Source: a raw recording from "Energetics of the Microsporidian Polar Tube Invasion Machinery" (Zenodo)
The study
Microsporidia are parasites whose spores carry a polar tube, the invasion apparatus used in germination. The authors filmed live Anncaliia algerae spores in a polar tube firing (germination) assay, in media with 0, 0.5, 1, 2, 3 or 4% methylcellulose, a thickener that raises the viscosity of the medium; 0% is the control.

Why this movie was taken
It is one of many clips collected across the methylcellulose series, each cropped in space and time around one spore. This one has a single greyscale transmitted-light channel (exact contrast method uncertain) and no fluorescent marker: brightness reflects refraction and focus. There are 176 frames, 7.59 ms apart (about 132 per second), covering 0 to 1.33 s; 0.1524 µm per pixel; field 30.2 µm wide by 73.3 µm high. Time 0 is only the clip start; the germination trigger, its timing and the temperature are unknown. Other spores and their tubes may be in view. All frames were kept, with light smoothing and a fixed nonlinear contrast curve that boosts faint detail. Objects out of focus may be hard to see, and events outside the crop are lost.

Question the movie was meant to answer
How does a spore behave in the firing assay at this methylcellulose concentration, and over what time course?

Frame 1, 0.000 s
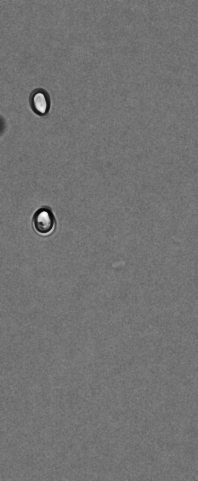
These are spores of *Anncaliia algerae*, an intracellular parasite that survives outside its host inside a rigid wall of protein and chitin. From other work, each dormant spore holds an infectious sporoplasm, a posterior vacuole, and a polar tube coiled beneath the wall and attached at the anterior anchoring disc. When germination is triggered, pressure is thought to build inside the spore, probably through water influx, until the thin apical wall gives way. The tube then shoots out, probably by turning inside out, and the sporoplasm with its nuclei is squeezed through it toward a host cell. In microsporidia this typically takes under a few seconds. Methylcellulose at 0.5% mildly thickens the medium, so the assay asks how external drag affects firing and so what energy the spore must supply.

At this moment neither in-focus spore shows an emerged tube. Both are compact ovals about 4 µm long with strongly refractile interiors, as expected of spores still packed with their contents. The lower spore has a small dark spot inside, which could be an internal structure such as part of the vacuole, or just its tilt and focus. Both therefore look unfired, but the image cannot tell a dormant spore from one already pressurising.

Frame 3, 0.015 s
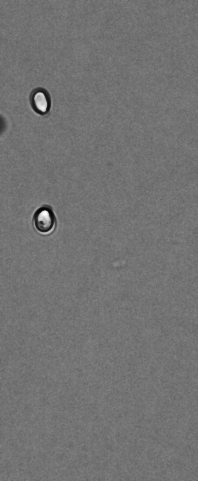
Neither spore has fired. Over these 15 ms no tube emerges from either wall, and both spores keep their oval outline and bright, refractile interior, so their contents still appear to be packed inside. The two spores and the out-of-focus neighbour shift together by a fraction of a micrometre, which points to drift of the sample or medium rather than recoil from a tube leaving one spore.

The lower spore carries a faint grey cap on the end facing the upper spore. It was already there at the start and has not grown, so it is not evidence of a tube beginning to emerge. It might be the spore's tilted end or the apical region, but the image cannot settle which. Pressure could be rising behind the stiff wall without any visible change, so this stillness cannot tell us whether germination has been triggered.

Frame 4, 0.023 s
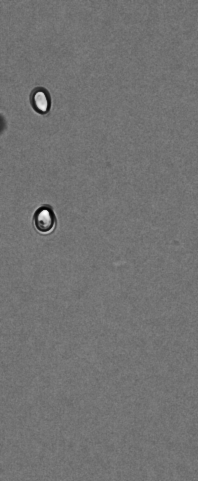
Both spores remain unfired. Over this single 7.6 ms step no tube leaves either wall, and each spore keeps its oval outline and bright, refractile interior, so there is no sign that a wall has opened or that contents have moved out. The grey cap on the lower spore and the dark spot inside it are also unchanged, which makes a tube already pushing out at the cap less likely, though one emerging out of focus could be missed. Both spores shift together by only about 0.1 µm, consistent with the shared drift noted earlier and not with one spore recoiling.

A stiff wall could hold rising pressure without visibly changing shape, so either spore may still be dormant or already primed to fire.

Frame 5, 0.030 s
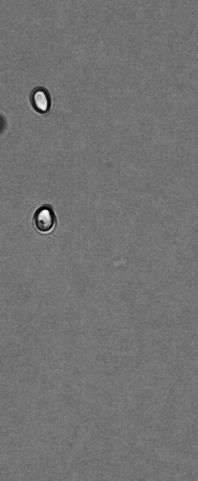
Neither spore has fired in this 7.6 ms step. No tube crosses either wall, and both spores keep their oval outline and refractile interior, so their contents still appear to be held inside. The grey cap on the lower spore looks slightly darker and better defined, but it extends no farther from the wall than before. A change this small could come from frame-to-frame noise or a slight shift in focus or tilt, so it is not yet evidence that the apical wall is giving way. If it were the start of tube emergence, the cap should lengthen into a thin process over the next frames.

The upper spore moves by only about 0.1 µm and the lower one by less, too little to suggest recoil. Any pressure building behind these stiff walls remains invisible here.

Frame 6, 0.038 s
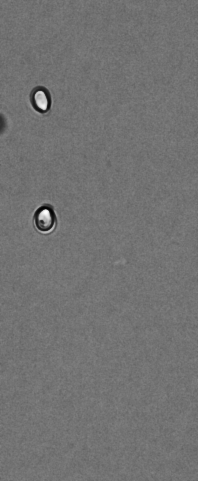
Both spores stay unfired over this 7.6 ms step. The upper spore keeps the same oval outline, thick dark rim and evenly bright interior, so its contents still appear to be sealed behind an intact wall. The lower spore also keeps its refractile interior and dark internal spot. Its grey cap has not lengthened into a thin process, so the slight darkening in the last frame was more likely a focus or noise fluctuation than the start of tube emergence. A very short tip, or one pointing out of the focal plane, could still be missed.

The upper spore moves a little under 0.1 µm, the same slow drift as in earlier steps, and gives no sign of recoil. If germination has been triggered in either spore, it is probably still in the phase before the wall opens, when pressure could rise without visibly changing the spore's shape; dormancy would look the same.

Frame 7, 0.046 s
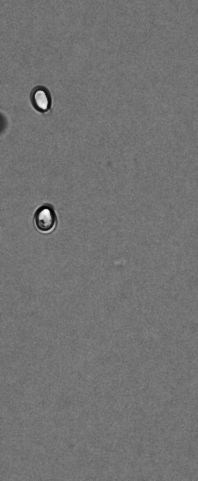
The upper spore may be showing the first hint of its wall opening, though this is not yet convincing. A faint grey smudge, roughly half a micrometre across, now sits just outside its rim, slightly to one side of the end facing the lower spore, where the previous frame showed little more than background. A polar tube beginning to push through the thin apical wall could look like this, but so could a slight tilt or focus change, and one 7.6 ms step cannot separate them. The spore's refractile interior is unchanged, so any tube that has emerged is very short and the bulk of the contents remains inside. The spore also shows no clear recoil.

The lower spore is still unfired: its grey cap has not lengthened and its contents look the same. If the upper spore is firing, the smudge should extend into a thin process within the next few frames.

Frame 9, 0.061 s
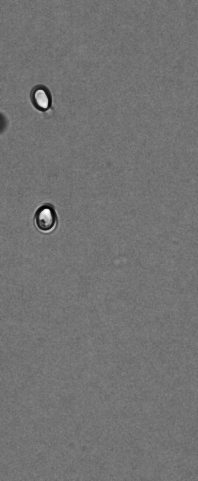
The upper spore has probably begun to fire. The smudge from the previous note has persisted and grown over two successive steps: a short grey spur now projects from the rim at the end facing the lower spore, with a faint light-and-dark patch beside it reaching roughly 1 µm from the wall. Steady growth from one spot makes flicker or a focus shift less likely. It is what a polar tube starting to push through the thin apical wall would look like, although escaping wall material or a little fluid could contribute to the patch.

The spore keeps its size and its strongly refractile interior, so most of its contents, probably including the sporoplasm, are still inside. It shifts only about 0.1–0.2 µm away from the protrusion, a direction that fits recoil but a distance too close to earlier drift to count as evidence. The lower spore remains unfired, with its cap and internal spot unchanged.

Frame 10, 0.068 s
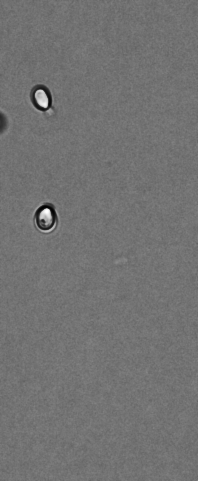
The upper spore's protrusion is persisting and becoming more distinct, which strengthens the case that its wall has opened and a polar tube is starting to emerge. The bright patch beside the grey spur is stronger than one step ago and reaches a little over 1 µm from the rim, still rooted at the same site, so a passing focus fluctuation is less likely. It remains a short, broad stub and not a thin thread, so it could be the folded leading tip of the tube, or ruptured apical wall with some escaping material.

Growth to about 1 µm over the last three steps implies only tens of micrometres per second, slower than the peak tube speeds reported in other work, typically above 100 µm/s. The tube may still be clearing the wall, or may be angled out of focus. The spore neither recoils nor loses its refractile interior, so most contents remain inside. The lower spore is unchanged and unfired.

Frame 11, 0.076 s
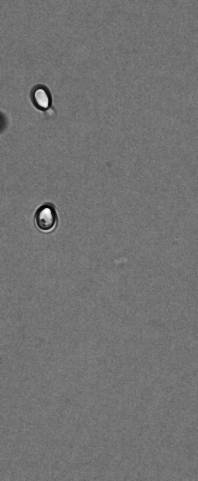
The upper spore is still pushing material out through its apical end, but slowly. The short bright stub with its grey edge stays rooted at the same place on the rim and now extends about 1 µm, having gained roughly 0.15 µm in this step, much as in the step before. That is about 20 µm/s, so the exit is advancing steadily rather than shooting out. A tube extending in the focal plane at 100 µm/s would have added about 0.8 µm in the same 7.6 ms. The spore may be forcing its apical wall open against resistance, its tube may be advancing partly out of focus, or some of the stub may be wall material or leaked fluid.

The spore keeps its outline and refractile interior, so there is no sign that the bulk of its contents has left, and it does not recoil. The lower spore's cap is no longer than before, so that spore still appears unfired.

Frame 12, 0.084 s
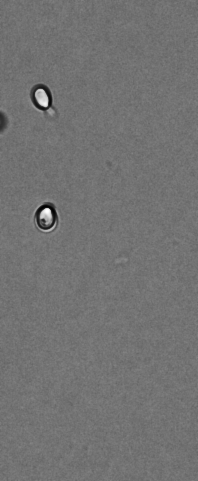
The upper spore is most likely pushing the start of its polar tube out through an opened apical wall. The stub has lengthened by about 0.2 µm, so its bright core now reaches roughly 1.2 µm from the rim. It looks like a short, straight process, with a bright core between two darker edges, rooted at the same point on the rim and roughly in line with the spore's long axis. That shape fits a tube better than a cloud of leaked fluid, which should spread sideways, though everted wall material remains possible.

The gain implies about 30 µm/s for this step, close to the measurement limit, and about 20 µm/s over the last few steps, which is slow for firing. The tube may be meeting resistance at the exit, or heading partly out of focus. The spore keeps its size and refractile interior and shows no clear recoil beyond shared drift, so the sporoplasm is probably still inside. The lower spore remains unfired.

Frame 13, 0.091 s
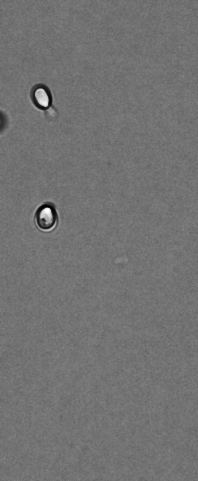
The upper spore continues to extrude its tube slowly. The bright core gains about 0.15 µm and now reaches roughly 1.4 µm from the rim, with grey edges on both sides that close around its tip about 2 µm out. Polar tubes are only about 0.1–0.2 µm wide, swelling to about 0.6 µm when loaded [PMC10468886], so this broad outline cannot be the tube's true width. A bright core flanked by dark bands is what a thin refractile tube lying out of focus would give. A tightly bent first stretch of tube, everted apical wall and anchoring-disc material, or a small bulge of escaping contents could add to it.

The advance stays near 20 µm/s, so fast extension is not yet visible. The spore keeps its outline and refractile interior without recoil, so most of its contents probably remain inside. The lower spore is unchanged.

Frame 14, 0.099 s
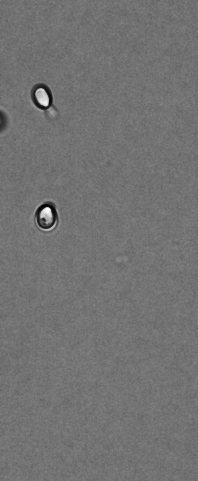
The upper spore keeps feeding out the start of its polar tube at the same slow, steady pace. The bright core now ends about 1.5 µm from the rim, a gain of about 0.15 µm in this step, and its dark flanks run nearly parallel to roughly 2.2 µm, in line with the spore's long axis. Growth straight outward from one apical point makes a bulge of escaping contents less likely than an emerging tube.

The advance is still about 20 µm/s, well below reported firing speeds, which reach about 300 µm/s in this species [PMC10468886]. The spore may be overcoming resistance as the tube's first turns pass through the opened wall, or the tube may be pointing partly along the line of sight, which would hide some of its length. The flanks' spacing of over 1 µm probably reflects a thin tube blurred by defocus, not its true width.

The spore keeps its outline and refractile interior, without recoil, so most of its contents probably remain inside. The lower spore is unchanged and still appears unfired.

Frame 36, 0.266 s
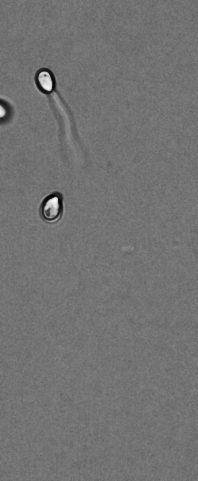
The upper spore is clearly firing its polar tube. A continuous process has grown from the apical exit to at least 11 µm, from about 2 µm at the start of this interval. Emergence stays near 20 µm/s until about 0.12 s, then speeds up to roughly 50–70 µm/s in the image plane, as if an initial resistance at the exit had been overcome; a tip leaving focus would hide some length.

The tube bends about 4 µm from the spore, and during the last 50 ms the bend stays near that distance while the far end advances by several micrometres. This fits a tube everting at its tip better than one pushed out whole from the base.

The spore holds its place among its drifting neighbours until about 0.20 s, then jumps almost 1 µm backward from the tube within about 45 ms, probably the reaction to drag on it. Its interior stays bright, so the sporoplasm is probably still inside; a dark mark that develops at its posterior end could be a vacuole rearrangement or tilt. The lower spore turns or tilts, without firing.

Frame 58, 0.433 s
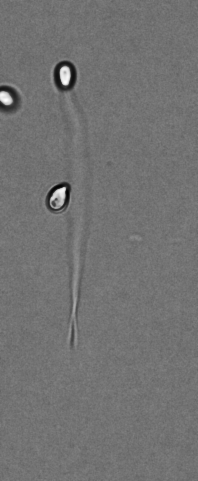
The upper spore's polar tube has entered its fast phase, lengthening from about 12 to 39 µm. The tip's in-plane speed rises from roughly 90–100 µm/s over the first 50 ms to above 200 µm/s by the end. The spore is probably still driving tube material outward under pressure, with no sign of drag stalling it. Some of the apparent acceleration may come from the tip turning into the image plane. The distal tube sharpens, then its core switches from bright to dark beyond an apparent crossing point, which most likely marks the tube passing through focus, not forking.

The bend stays about 4 µm from the spore while only the far end advances, strengthening the case for eversion at the tip. The spore swings about 2 µm sideways relative to its drifting neighbours, aligning with the tube, and its earlier recoil does not continue. Its interior looks narrower behind a thicker rim, which may be defocus, so sporoplasm exit cannot be judged. The lower spore remains unfired as the tube passes beside it.

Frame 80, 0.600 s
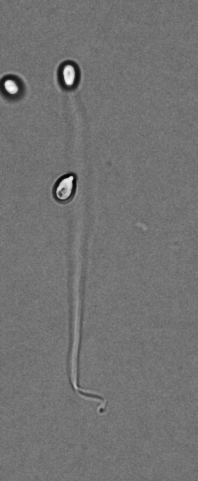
The upper spore's polar tube goes from fast extension to near-arrest in visible length. Its contour grows from about 39 to 52 µm, nearly all by 0.55 s. The tip runs at roughly 170 µm/s for the first 15 ms and 115–140 µm/s until about 0.49 s, slows to about 100 and then below 50 µm/s, then swings sideways and curls back slightly. Eversion is probably finishing or losing pressure, though growth out of focus could be hidden.

The distal few micrometres turn wavy, then fold at a sharp kink, so tube already laid down is flexing. That could be buckling as the tip meets drag or a surface, or relaxation as the drive fades. The earlier crossing has gone, supporting a focus effect over forking.

The neighbouring spores drift about 1.5–2 µm while the fired spore hardly joins them, perhaps because its long tube drags or touches a surface. A dark dot now marks the tip: the tube curling out of plane or, less securely, emerging cargo. The spore's interior stays bright, so sporoplasm transfer is unproven. The lower spore remains unfired.

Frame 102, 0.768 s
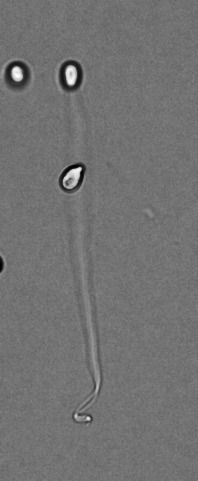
The upper spore's polar tube has essentially stopped lengthening, so eversion is probably complete or nearly so. Its visible contour is about 53 µm, against 52 µm before, within tracing error. The tube is instead reorienting: its distal 6-8 µm swings around the kink from one side of the shaft to the other, shortening sharply in projection midway and ending in a small hook. A J-shaped hook at the tip of the extruded tube is known in this species [PMC10468886]. The shaft blurs, then sharpens, as its end shifts about 3 µm sideways. This is motion in depth, perhaps stored bend or twist relaxing or residual flow through the tube; ambient drift may contribute, but explains only about 1 µm of the shift.

The neighbours drift roughly 2 µm while the fired spore stays nearly still. Free tube would be carried along, so surface contact or slower flow at its depth now seems likelier than my suggestion of tube drag.

The tip's earlier dark dot is now bright, favouring a focus effect over cargo. No sporoplasm droplet is visible, and the spore's interior is unchanged. The lower spore remains unfired.

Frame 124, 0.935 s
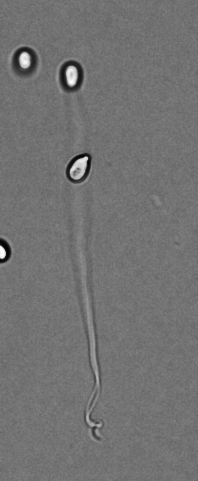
The upper spore's polar tube may still be creeping forward, so my statement that it had essentially stopped was too firm. A dark stub appears just beyond the terminal hook by 0.80 s and lengthens gradually into a curved process of about 2-2.5 µm. The visible contour rises from about 53 to 55 µm, at only 10-15 µm/s, well under a tenth of peak speed. This could be the last eversion under fading pressure, or finished tube tilting into view; the dark contrast suggests it lies at a different depth from the bright hook.

The distal 6-7 µm also swings about 2 µm sideways around the kink, while the shaft barely moves. Drift could help the swing, but the new process points against the neighbours' drift along the tube, favouring growth or unbending over passive transport.

The fired spore stays nearly still while its neighbours drift about 2 µm, again suggesting that it is held. Its interior is unchanged and no sporoplasm droplet appears at the tip, so transfer remains unproven. The lower spore remains unfired.

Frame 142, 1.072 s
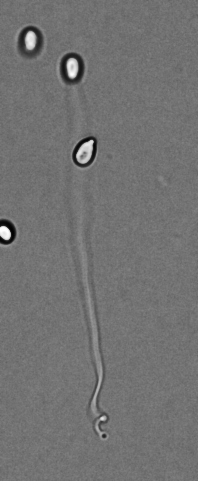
The upper spore's polar tube now looks almost fully extended. Its contour stays near 55–56 µm, with any gain under about 1 µm in 0.14 s, so the slow creep in the last note has largely faded or was partly tube tilting into view. The terminal process still changes: from about 1.03 s it turns from a dark stub into a bright S-shaped curve ending in a dark dot, while the bowed stretch before it straightens slightly. Residual bend is probably relaxing as the end moves through focus. The dot could be tube seen end-on or, less securely, the first emerging cargo; an earlier dot here turned bright, and this one has not swollen into a droplet.

The fired spore and the tube's kink now shift back together by about 1.1 µm, against roughly 3 µm for the neighbours, so my suggestion that the spore is held was too strong. Slower flow at its depth, or weak surface friction, fits better. Its interior stays bright, leaving sporoplasm transfer unproven; the lower spore remains unfired.

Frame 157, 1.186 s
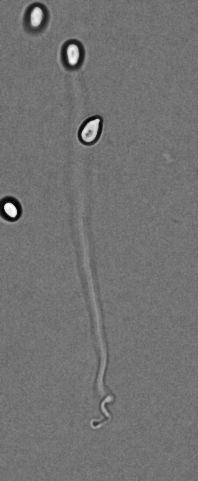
The upper spore's polar tube is still remodelling its far end, so "almost fully extended" at 1.072 s may have been premature. Until about 1.15 s the terminal process keeps its short C shape with a dark end. Over the next 40 ms that dark end draws out into a bar, then a bright segment bending the opposite way, adding roughly 2 µm and finishing in a tiny ring with a dark centre. This could be a last burst of eversion, or tube that ran steeply in depth now tilting into view. Either favours the earlier dot being tube seen end-on, not emerging cargo; the new ring has not swollen into a droplet.

The fired spore drifts back about 2 µm, the kink about 3 µm and the neighbours about 3.5 µm. The tube's far end is thus carried almost freely, while the spore lags, perhaps in slower fluid; the reduced spacing may reflect the shaft tilting. The spore's interior remains bright, so sporoplasm transfer stays unproven, and the lower spore remains unfired.

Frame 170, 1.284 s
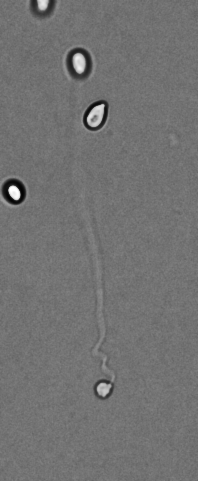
The upper spore has delivered what is most likely its sporoplasm: a refractile droplet now sits at the polar tube's far end. The ring at 1.186 s was probably the first emerging cargo; it swells to about 3 µm across by 1.25 s, then plateaus and becomes slightly lobed. The infectious cell probably re-expands after being squeezed through the narrow tube.

As the droplet swells, the tube seems to empty: its shaft loses roughly a third to a half of its contrast along most of its length, including the well-focused distal part. The tube's ends also draw together. Mostly between 1.22 and 1.27 s, the spore moves about 1.4 µm tubeward, against its neighbours' drift, while the droplet moves about 5 µm back, twice their drift. The visible contour falls from about 57 to 47-48 µm. Elastic recoil as internal pressure drops could explain this, and this species' tube is known to shorten rapidly once the sporoplasm is released [PMC10468886]; tilt may contribute.

The fired spore stays bright inside, but the dark mark it had carried since firing fades between 1.19 and 1.23 s, as its contents leave; a focus change could also hide it. The lower spore remains unfired.

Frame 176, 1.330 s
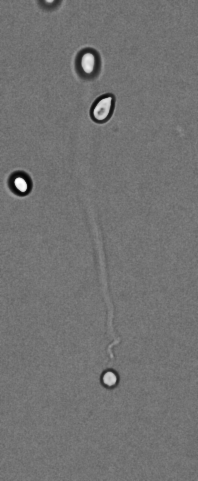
The sporoplasm is rounding up at the far end of the polar tube, and is probably still attached. The slightly lobed droplet is smooth and round by about 1.30 s and stays about 3 µm across; membrane tension probably rounds the cell. From then on a gap of about 1–1.5 µm separates it from the visible tube end. The emptied tube is faint, however, so a stretch out of focus could bridge the gap, and the droplet still moves toward the spore faster than its neighbours drift, as if the tube were pulling it. In other microsporidia the sporoplasm droplet stays on the tube tip for several minutes [PMC7040029], so release is not shown here.

The fast recoil has largely ended: spore and droplet approach by only about 1.6 µm, while the distal zigzag bends the other way. The spore keeps pace with its neighbours sideways but does not follow their roughly 1.1 µm drift along the tube. This weakens my slower-fluid explanation and favours lingering tube pull, though tilt may contribute.

This spore took about 1.15 s from first protrusion to probable cargo, with most tube extension done by 0.55 s. The lower spore never fired.

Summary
An *Anncaliia algerae* spore stores a coiled polar tube and an infectious sporoplasm inside a stiff wall. Pressure is thought to drive the tube outward, probably by eversion, and then push the sporoplasm through it. The upper spore did not visibly change until a faint apical protrusion appeared at 0.046 s. This grew steadily at only about 20 µm/s to a stub of about 1.4 µm by 0.091 s, probably the opening wall and first tube, and sped up after about 0.12 s. The tube measured about 11 µm at 0.266 s and 39 µm at 0.433 s, with in-plane tip speed peaking above 200 µm/s. It reached about 52 µm by 0.55–0.60 s. A bend stayed near the spore while the far end advanced, supporting tip eversion, and the spore recoiled almost 1 µm at 0.20–0.24 s. The distal tube then kinked and swung, with slow apparent gains to about 57 µm. A tiny ring at the tip (1.186 s) swelled by 1.25 s into a droplet about 3 µm across, most likely the sporoplasm, as the tube faded along its length and its ends drew together. By 1.30 s the droplet was round and probably still attached. The lower spore never fired.

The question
The movie answers the question partly. It gives the time course of one spore in 0.5% methylcellulose clearly: first protrusion at 0.046–0.061 s, slow emergence to about 0.12 s, main extension to 0.55 s (0.266, 0.433 and 0.600 s), little net growth afterwards (0.768–1.186 s), and probable cargo release at 1.19–1.28 s, about 1.15 s after first protrusion. This elongation, static phase and cargo release match the phases described for microsporidia, and the whole process has been reported to take about 1.6 s in this species [PMC10381864]. This viscosity therefore did not prevent long, fast firing. The trigger time is unknown, so any delay before the wall opened cannot be measured. Speeds and lengths are in-plane minima, because parts of the tube left focus. One 0% control clip in the same dataset runs through the same steps, with extension taking about 0.26 s and cargo appearing about 0.7 s after first protrusion, but one spore per condition cannot show what methylcellulose changed.

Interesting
The spore's probable cargo became visible about 0.6 s after most tube extension ended. Transit through the narrow tube, rather than eversion, may limit delivery, although in this species transfer can begin when only half the tube is out [PMC10229552]. I am fairly confident of the delay, less so of its cause. Labelling nuclei or sporoplasm membrane during fast imaging would track cargo along the tube.

The tube lost roughly a third to a half of its contrast along most of its length as the droplet swelled, and its contour fell from about 57 to 47–48 µm (mostly 1.22–1.27 s). The tube had probably been filled with cargo, then emptied and recoiled elastically. Confidence is moderate, because tilt could mimic shortening and some fading, but the in-focus part faded too and the control tube did the same. Fast volumetric imaging of tube length and width, with tethered spores, would test this.

The fired spore stayed refractile after the droplet appeared, as the 1.330 s frame shows and as in the control clip, while its internal dark mark vanished during cargo release. An expanded posterior vacuole could fill the spore, or the wall, defocus and compressed contrast could keep it bright. The observation is firm, but the explanation is a guess. Vacuole and cytoplasm dyes, or quantitative phase imaging before and after firing, could distinguish these.

